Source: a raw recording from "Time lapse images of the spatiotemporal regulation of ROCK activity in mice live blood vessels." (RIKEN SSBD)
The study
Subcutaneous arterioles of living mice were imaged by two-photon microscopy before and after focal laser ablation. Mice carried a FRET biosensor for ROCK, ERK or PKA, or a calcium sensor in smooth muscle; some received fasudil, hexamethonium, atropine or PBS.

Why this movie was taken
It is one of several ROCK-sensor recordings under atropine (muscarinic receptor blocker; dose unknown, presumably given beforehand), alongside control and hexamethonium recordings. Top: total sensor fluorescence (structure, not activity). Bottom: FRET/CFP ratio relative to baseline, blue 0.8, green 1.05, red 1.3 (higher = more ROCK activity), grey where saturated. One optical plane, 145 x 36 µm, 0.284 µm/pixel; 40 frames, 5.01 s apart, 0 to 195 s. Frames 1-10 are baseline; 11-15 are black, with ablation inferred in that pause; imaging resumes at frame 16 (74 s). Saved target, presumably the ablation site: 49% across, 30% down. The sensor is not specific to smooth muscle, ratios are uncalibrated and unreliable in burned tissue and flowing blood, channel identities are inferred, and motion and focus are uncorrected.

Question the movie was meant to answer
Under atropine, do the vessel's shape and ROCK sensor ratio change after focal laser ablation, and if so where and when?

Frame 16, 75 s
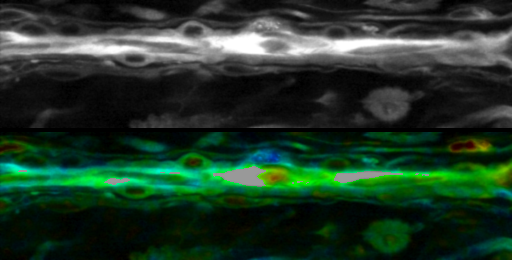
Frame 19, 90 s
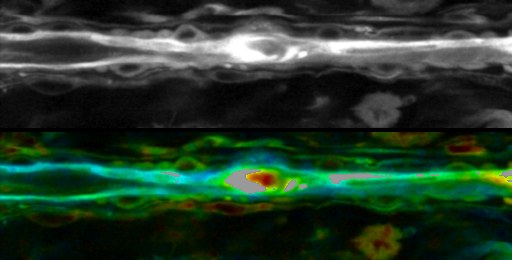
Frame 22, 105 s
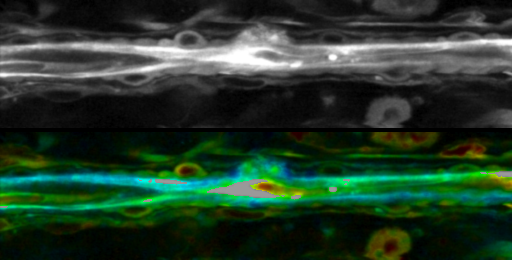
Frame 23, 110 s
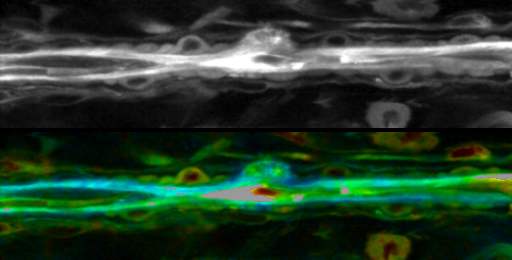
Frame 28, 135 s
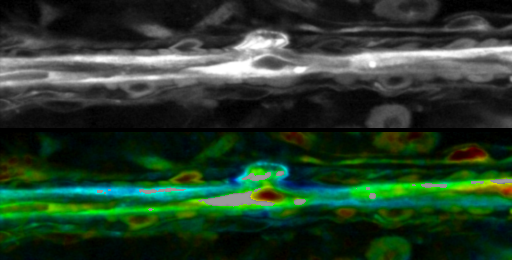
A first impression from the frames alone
Brief ROCK-ratio rise in non-mural cells that follows the constriction. Seen: at 75 s the vessel is already constricted, but the distant cell still has its baseline ratio. By 80 s it and the outer cells opposite the burn read clearly higher. The outer-cell signal weakens by about 105 s; the distant cell stays high until about 125 s and is near its earlier level by 130-135 s. Established: injured cells release ATP and other signals that can activate RhoA/ROCK in neighbours. Inference: this may be a diffusing injury signal or a response to tissue stretch. The cells are dim and change section, so the rise may be optical.

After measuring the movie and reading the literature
Some cells around a burned artery briefly respond
Seconds after a laser burns a spot on a small artery in a living mouse, some of the cells in the tissue around it (11 of 19 cells or small cell groups measured) show a 9-20% rise in a Rho-kinase sensor signal that then fades, but what triggers it was not tested.

No test of cause was possible here, and one test went against the simplest cause. What is seen is this: after an arteriole is burned and closes, some cells outside its wall show a short rise in the ROCK-sensor ratio.

In this movie a round cell 43 um from the target reads 1.03 at 75 s, with the vessel already closed, then 1.13 one frame later, peaks at 1.18 and is at 1.00 by 150 s. Outer cells opposite the burn rise to 1.13 and recover sooner. A large cell on the target side does the same but decays more slowly. Five other tracked cells rise only 3-7%, so the response is selective.

Over five movies, 11 of 19 cells or small groups rise at least 9% within a minute. All four round cells in atropine movie 9e do so and recover; two regions each in atropine 11f and hexamethonium 8f do, and one slower cell in 7c. The regions were picked by eye. The control movie is unresolved: two outer cells look higher, but the measured outer band is flat. I cannot say what the drugs do.

Could the imaging have made it? These are single-plane images, smoothed, scaled to each movie and stored as clipped colours, from which I recovered ratios; raw channels were not available. In the main movie the ratio follows the cells' brightness (0.53 and 0.76), and the ring's area (0.72), so focus may shape its size. Yet the first jump comes with area, position and brightness almost unchanged, and in 9e brightness hardly correlates with ratio. In 9e the muscle ratio rises later, as the cells fall. Mixing with cyan muscle would lower these cells' ratio, not raise it. I put a real sensor change at about 85%.

Sustained stretch does not explain it: the main vessel stays about 5-6.5 um across through frame 33 while the ring cell returns to rest. A brief response to movement remains possible, and a second rise at re-closure would suit it. A diffusing signal gets support from 9e, where the nearest cell rises first and lasts 38 s against 22-27 s. But across 19 regions rise and distance are not significantly related (rho -0.30, p 0.22), and in the main movie the sign reverses. I hold a soluble signal at about 45%.

The nearest paper opened, read as an abstract, reports ATP-dependent endothelial calcium waves and constriction after laser injury. Calcium raises ROCK activity in cultured fibroblasts. What is left as new is the ROCK readout and the cells outside the wall; the source paper was not found and may already report them.

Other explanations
1. Tissue strain, rapid movement or loss of flow (about 25%). For: rises start around constriction and return at re-closure, 185-195 s. Against: ratio is near baseline in the first constricted frame and decays while the vessel stays narrow. This disfavours sustained stretch only; an adapting response to fast movement is not excluded.
2. Optical: focus, section, donor or background change (about 15%). For: one plane, moving tissue, brightness correlations in the two main cells, ring cell donor-like signal low at frames 17-19; 8f intensity falls as ratio rises (-0.60, -0.82). Against: frame 16-17 step with unchanged section, acceptor-like gain in several cells, 9e without brightness correlation, different decay times.
3. Real sensor change not due to ROCK: other kinase, autofluorescence, ion or pH effect (about 15%); untestable here.
4. Direct laser hit: unlikely, because most cells read near baseline in the first image and then rise.

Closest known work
PMC13738708, nearest (opened; only abstract-length text available): laser injury gives vasoconstriction and calcium waves spreading about 200 um in vivo; the waves need extracellular ATP and purinergic receptors beyond the first ring of cells. Same: focal injury, constriction, fast signal in unburned cells. Differs: endothelial calcium. What is left as new: a ROCK sensor, and cells outside the vessel wall.
PMC11548655 (opened): ionomycin raises RhoA and ROCK sensor activity in cultured mouse fibroblasts through calmodulin/CaMKII. Same: a calcium-to-ROCK route in non-muscle cells. Differs: culture, minutes-long rise, no injury.
PMC5112504 (not opened; abstract): stretch-released ATP activates ERK in bladder lining of FRET mice; different kinase and tissue.
PMC7383902 (opened, passages): FRET intravital review; its ROCK passages concern cancer.
PMC4188025 (not opened; abstract): arteriole muscle calcium in biosensor mice, no injury.

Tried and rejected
Distance law: tested, not supported (rho = -0.30, p = 0.22, n = 19). Sustained stretch: disfavoured. Change of section as sole cause: disfavoured by the frame 16-17 step, but brightness/area correlations in the main movie remain. Donor dimming as sole cause: disfavoured in the target-side cell and three 9e cells; partly present in the ring cell; the split depends on an assumed baseline channel ratio. Dark background: changes 0-0.06, no matching step. Control 3c: my first window was dominated by muscle, so its 'no rise' is withdrawn; eye and measurement now disagree. Fixed windows in 11f and part of 8f mix neighbouring cells and are cruder than the segmented cells. The 9e bottom-left cell loses about half its intensity across the pause (baseline mask likely wrong); only its post-pause course is used. The baseline muscle width in 9e is unreliable. Regions were chosen by eye after looking at the movies, so 11 of 19 is not an unbiased rate.

